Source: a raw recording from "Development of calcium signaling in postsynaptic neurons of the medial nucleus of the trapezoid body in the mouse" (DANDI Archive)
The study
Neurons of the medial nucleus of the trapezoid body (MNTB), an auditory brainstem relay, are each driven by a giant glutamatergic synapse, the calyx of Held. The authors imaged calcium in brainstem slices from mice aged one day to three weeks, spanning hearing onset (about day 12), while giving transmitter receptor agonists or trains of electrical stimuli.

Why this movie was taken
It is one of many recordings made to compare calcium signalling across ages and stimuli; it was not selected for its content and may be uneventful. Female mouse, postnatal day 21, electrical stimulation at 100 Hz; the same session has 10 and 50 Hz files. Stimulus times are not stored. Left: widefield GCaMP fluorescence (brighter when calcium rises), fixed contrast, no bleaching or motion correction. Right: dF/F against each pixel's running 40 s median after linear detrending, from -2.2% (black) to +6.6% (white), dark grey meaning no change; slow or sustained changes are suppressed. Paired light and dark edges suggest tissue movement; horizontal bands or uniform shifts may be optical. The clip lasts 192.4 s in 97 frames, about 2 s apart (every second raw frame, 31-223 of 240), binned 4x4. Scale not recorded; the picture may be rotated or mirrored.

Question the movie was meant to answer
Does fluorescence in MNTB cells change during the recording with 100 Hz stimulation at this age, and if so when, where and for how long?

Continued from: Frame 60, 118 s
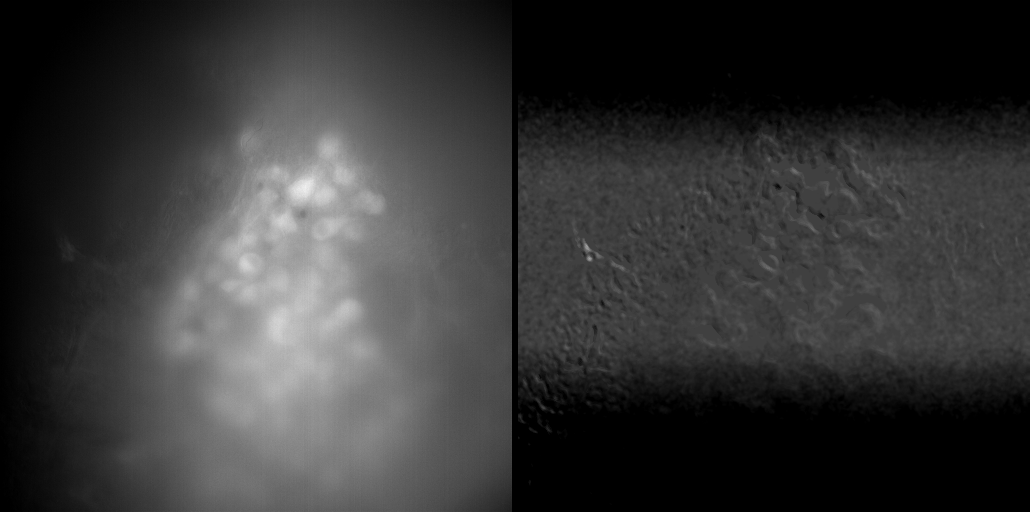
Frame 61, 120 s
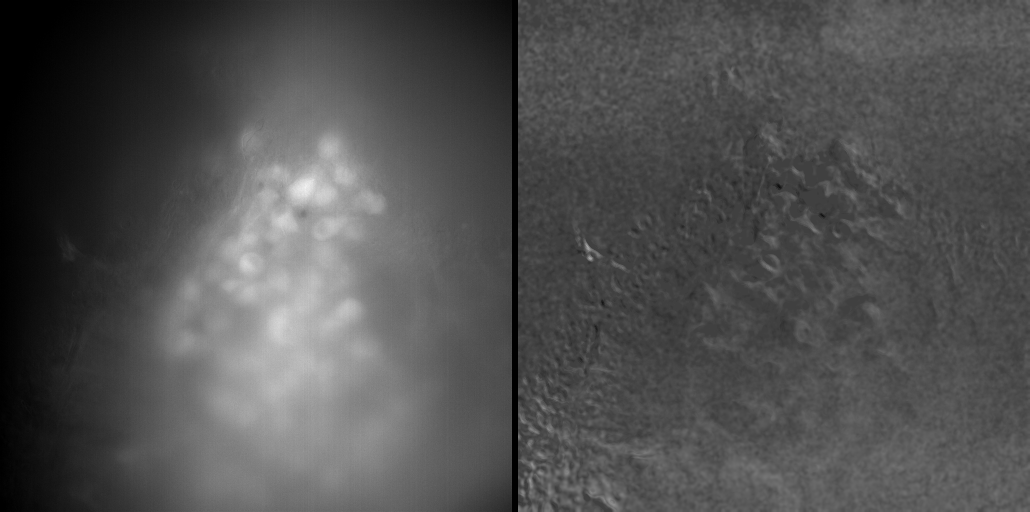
The principal neurons again show no calyx-driven rise. The large change from 118 to 120 s is the outer bands recovering from below the display floor to slightly above no change, across deep and cell-poor tissue alike, so it is another optical swing. The surrounding tissue lifts at least as much as the sharp somata, whose rims stay the same in raw GCaMP fluorescence.

Against this lift, the ring-shaped neuron, a deeper rounded soma and a cell on the lower flank carry slightly clearer pale arcs. Calcium entering a soma should fill its cytoplasm, whereas these arcs trace only parts of the outlines and were mostly present at 118 s. A residual sideways or focal offset is likelier, though a small rise cannot be excluded. Flat patches beside them read no change, probably because those pixels sit at their running median in a slow drift; these patches, at least, are not at a transient's peak.

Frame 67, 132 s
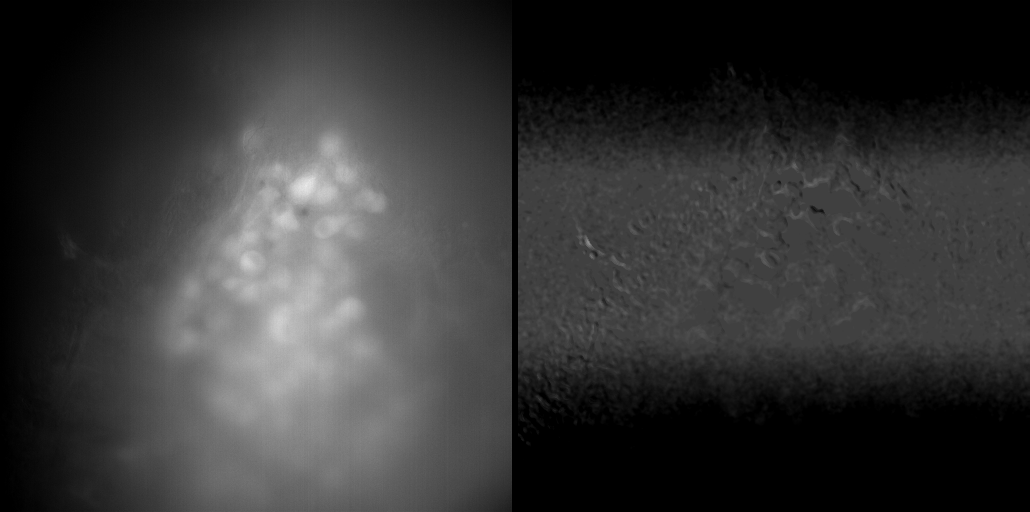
The principal neurons remain without a detectable calyx-driven rise from 120 to 132 s. The pale arcs on the ring-shaped neuron and the deeper rounded somata fade from about 126 s and are faint by 132 s, without ever filling the cytoplasm, which supports a relaxing displacement. The outer bands brighten at 124 s, darken at 128 s, brighten again at 130 s and fall below the display floor at 132 s across cell-poor and deep tissue alike, while soma rims hold in raw GCaMP fluorescence, so these swings are optical.

One change does not simply follow the bands: blurred tissue at the deep lower end of the nucleus turns faintly pale at 124 s and stays so through 130 s, under both bright and dark bands. Calcium in out-of-focus cells could do this, but mottling above the nucleus strengthens at the same moment and the sharp somata do not join in, so a small focal shift is likelier. At 132 s the dark band hides this tissue, so its later course cannot be judged here.

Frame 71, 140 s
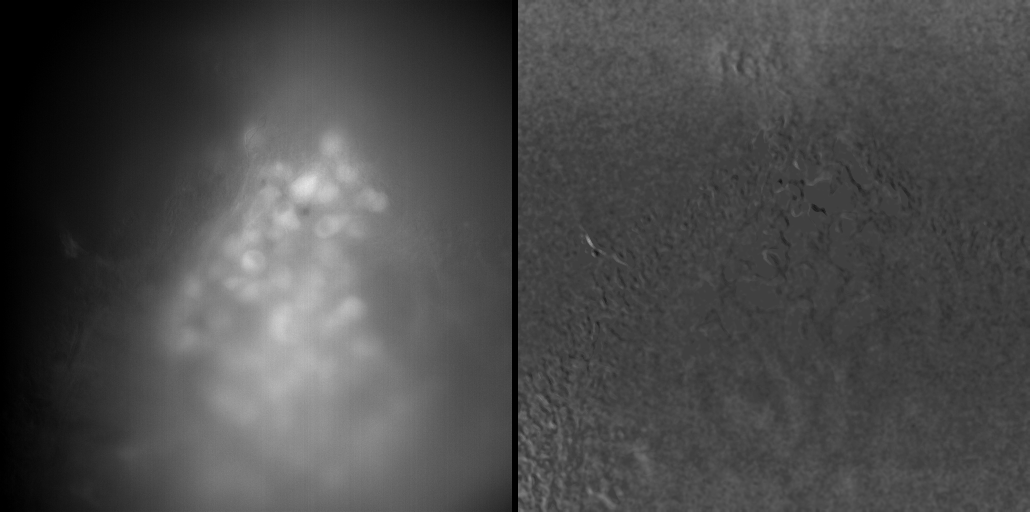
The principal neurons stay near baseline from 132 to 140 s, with no soma filling as calyx-driven calcium entry would require. The outer bands recover partly by 134 s, stay dark through 138 s, then lift above no change at 140 s. That lift is strongest in tissue above the nucleus, where there are few sharp somata, and weak across the cluster, so it is again optical.

The deep lower end of the nucleus can be judged again at 140 s. Its blurred tissue is only faintly mottled and barely paler than its surroundings, so a sustained calcium rise in out-of-focus cells since 124 s now looks less likely, though one that has already cleared is not excluded.

The ring-shaped neuron keeps a faint partial arc, and the isolated structure outside the nucleus its paired edges, so a small displacement remains. Flat patches among the central somata probably sit at their running median, which argues against a transient peak there at 140 s.

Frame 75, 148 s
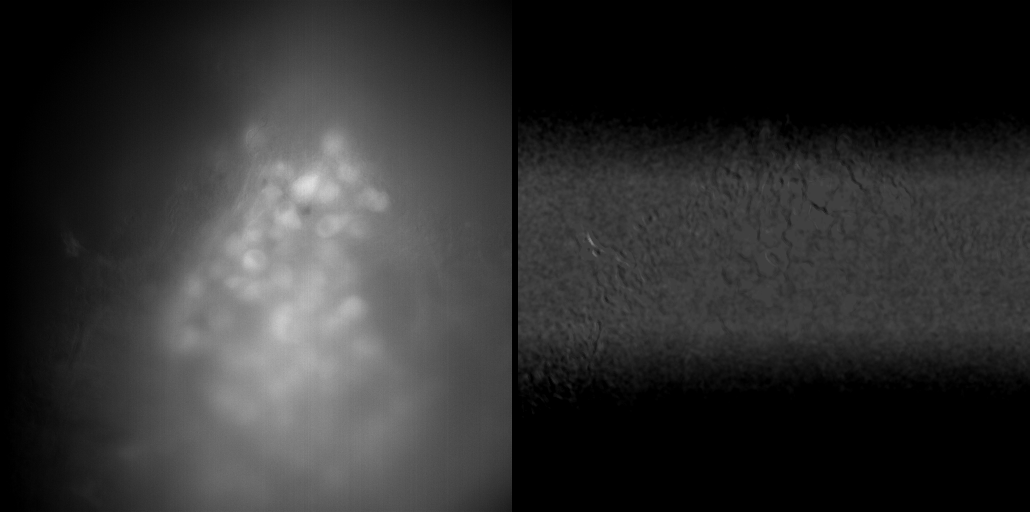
The principal neurons stay at baseline from 140 to 148 s, with no soma filling as calcium entry during a calyx-driven train would require. The outer bands drop below the display floor at 142 s, rise slightly above no change at 144 s, nearly level at 146 s and drop again at 148 s. Cell-poor and deep tissue follow these swings together while soma rims hold in raw GCaMP fluorescence, so they remain optical.

The frames at 144 and 146 s leave the whole nucleus visible. The central somata stay flat, bordered mainly by thin dark lines, and the ring-shaped neuron keeps only its faint partial arc. Those outlines, with the paired edges on the isolated structure outside the nucleus, change little, so a small residual displacement explains them better than calcium. The blurred tissue at the deep lower end shows no paleness of its own at 144 or 146 s, further weakening a sustained rise there. A sub-percent or very brief response could still be missed.

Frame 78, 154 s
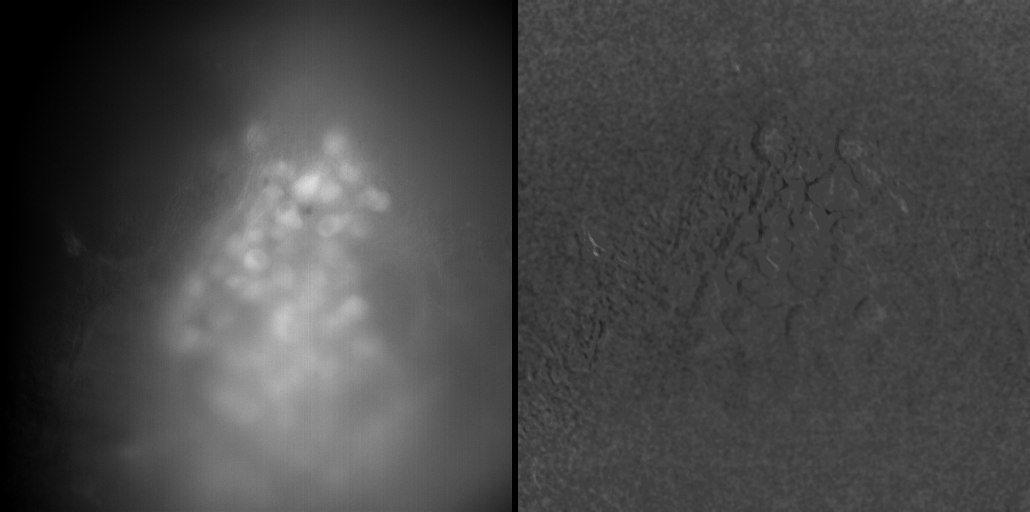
The principal neurons still show no calyx-driven calcium rise, and the slice's continuing sideways creep briefly quickens. From 152 to 154 s, dark arcs strengthen on one side of the two upper-tip cells and several deeper lower-cluster somata, all facing the isolated structure outside the nucleus. Fainter pale arcs appear on the opposite side of some cells, the side toward which the raw cluster is moving. Calcium entering through voltage-gated channels should fill a soma's cytoplasm, whereas this shared direction points to displacement.

The upper-tip cells look faintly filled at 150 s, but mostly outlined at 152 s and only mottled at 154 s. The early paleness coincides with the outer-band loss, which bright cells partly resist. A small rise there is possible but unsupported by the sharper neighbours. The bands recover across cell-poor and deep tissue by 152 s, leaving the nucleus clearly visible and its central somata flat.

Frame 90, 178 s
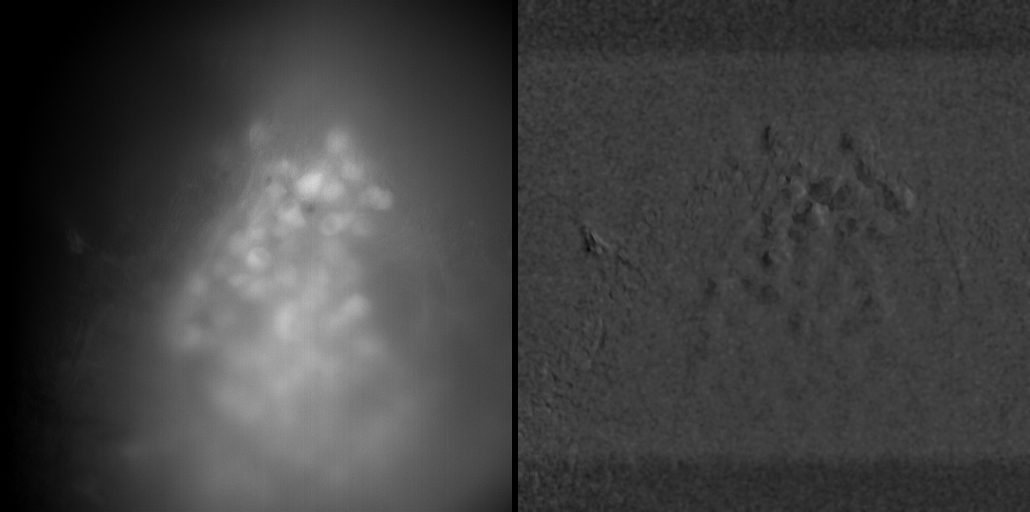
The principal neurons show no calyx-driven calcium rise from 154 to 178 s, while the slice's sideways creep pauses and then resumes. Edges strengthen at 158 s, when the quicker creep ends; the cluster then almost stops, without returning, and the edges have largely gone by 162 s. At 162 and 166 s the central somata are almost flat, giving the clearest view of the clip so far, in which a synchronous rise of a few percent should have stood out. The outer-band loss at 170 s is again optical, and the edges then visible on the somata are partial and weaker by 174 s.

By 178 s many sharp somata carry dark patches. Pumps and exchangers clearing a calcium load could dim them, but no somatic rise came first. The raw cluster and the isolated structure outside the nucleus have moved together, and dark borders mark the side they left. Displacement is therefore likelier, probably with a slight focus change where patches look filled.

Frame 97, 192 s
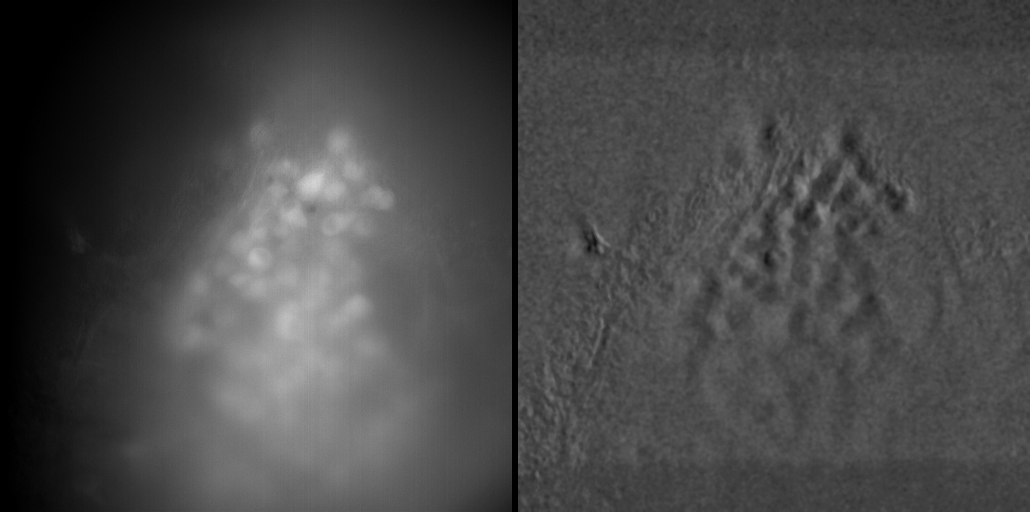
The principal neurons end the clip without a calyx-driven calcium rise that I can separate from movement. Dark patches on the somata deepen through 182-188 s, pale borders and gaps appear beside them, and the pattern persists to 192 s. The isolated structure and fibre tracts show the same pairing, and the raw cluster slides further in the same direction, though more and more slowly. The edges can grow while the slice slows because, near the end of the clip, the baseline can draw only on earlier frames, when the tissue lay elsewhere. Net calcium removal might darken somata, but it would not sharpen fibres outside the nucleus, and when the cells are followed as they move they dim no more than the neuropil around them beyond a trace. The 188 s outer-band loss leaves this pattern unchanged, so it is separate and optical.

By 190-192 s, faint pale mottling also reaches the blurred deep cells. Calcium there is possible, but gradual onset alongside the edges favours drift.

Across the clip, no synchronous soma-led response is evident. Possibly mature clearance and brief spikes kept it small, or stimulation failed to recruit these calyces; brief, sustained or movement-masked responses remain possible.

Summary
MNTB principal neurons are each driven by a calyx of Held. Its glutamate fires the neuron, spikes open voltage-gated calcium channels, and pumps, exchangers and buffers limit and clear the calcium; the pump PMCA2 is present in these somata (PMC5304411). GCaMP reports that balance. In this P21 slice the sharp somata kept their rims and relative brightness, and none filled in the way synchronous calcium loading should. Nearly flat views at 60-64, 144-146 and 162-166 s showed no rise of a few percent across the cluster. The slice was never still: it crept sideways by about one soma width over the clip. Fluorescence stepped up abruptly at 90 s, as a smooth slope strongest in tissue beside the nucleus, with somata and neuropil gaining the same 1.6%. From 92 s the slice jolted across its drift, by about 0.4 of a soma width at 96 s, while the flank brightening faded by about 102 s. The paler somata at 82-90 s and 96-110 s and the darker ones from 178 s came with matching opposite borders, also outside the nucleus; they reflect displacement from a running baseline. Repeated outer-band swings (for example 16, 56, 132 and 170 s) crossed cell-poor tissue alike and were optical.

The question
The movie answers only partly. Fluorescence changes repeatedly, but I found no soma-led change attributable to 100 Hz stimulation, so I cannot give a neuronal response time, place or duration. The best candidate for the stimulus time is 90 s: three other 100 Hz recordings, from other animals, also brighten abruptly part-way through with tissue movement. In those too, somata and surroundings rise about equally, so the step may be diffuse calcium in axons and out-of-focus cells, or a light or mechanical change tied to stimulation. At 90 s the somata gained no more than the neuropil beside them, which counts against a synchronous soma-led rise of about 1% or more. The 96-110 s patches disappear as a soma-led signal once the tissue is aligned. Without stimulus times, I cannot tell a failed or subthreshold drive from rapid mature clearance. Small, brief, sustained or movement-masked responses remain possible.

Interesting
Somata differ in GCaMP distribution: some, including the ring-shaped neuron, are rimmed, while others look filled. Filled nuclei could mean high expression or stressed cells; in neonatal cortical slices GCaMP-filled neurons and dying cells are both abundant near the cut surface (PMC11232372), though defocus can mimic filling. I am confident of the difference for sharp cells, not of its cause. Confocal stacks with a nuclear dye and a viability marker would test it.

The 90 s step and the jolt that followed may share a cause, such as the stimulus itself or something touching the bath. Repeating it with logged stimuli, a calcium-insensitive reference fluorophore, and glutamate-receptor or sodium-channel block would separate diffuse calcium from altered light.

Raw fluorescence is about 13% lower at 192 s than at 0 s, in somata and surrounding tissue alike, while the somata stay as sharp. Bleaching is likeliest; falling resting calcium is possible but weakly supported. Unstimulated recordings at different light doses and a ratiometric or lifetime calcium indicator would tell.

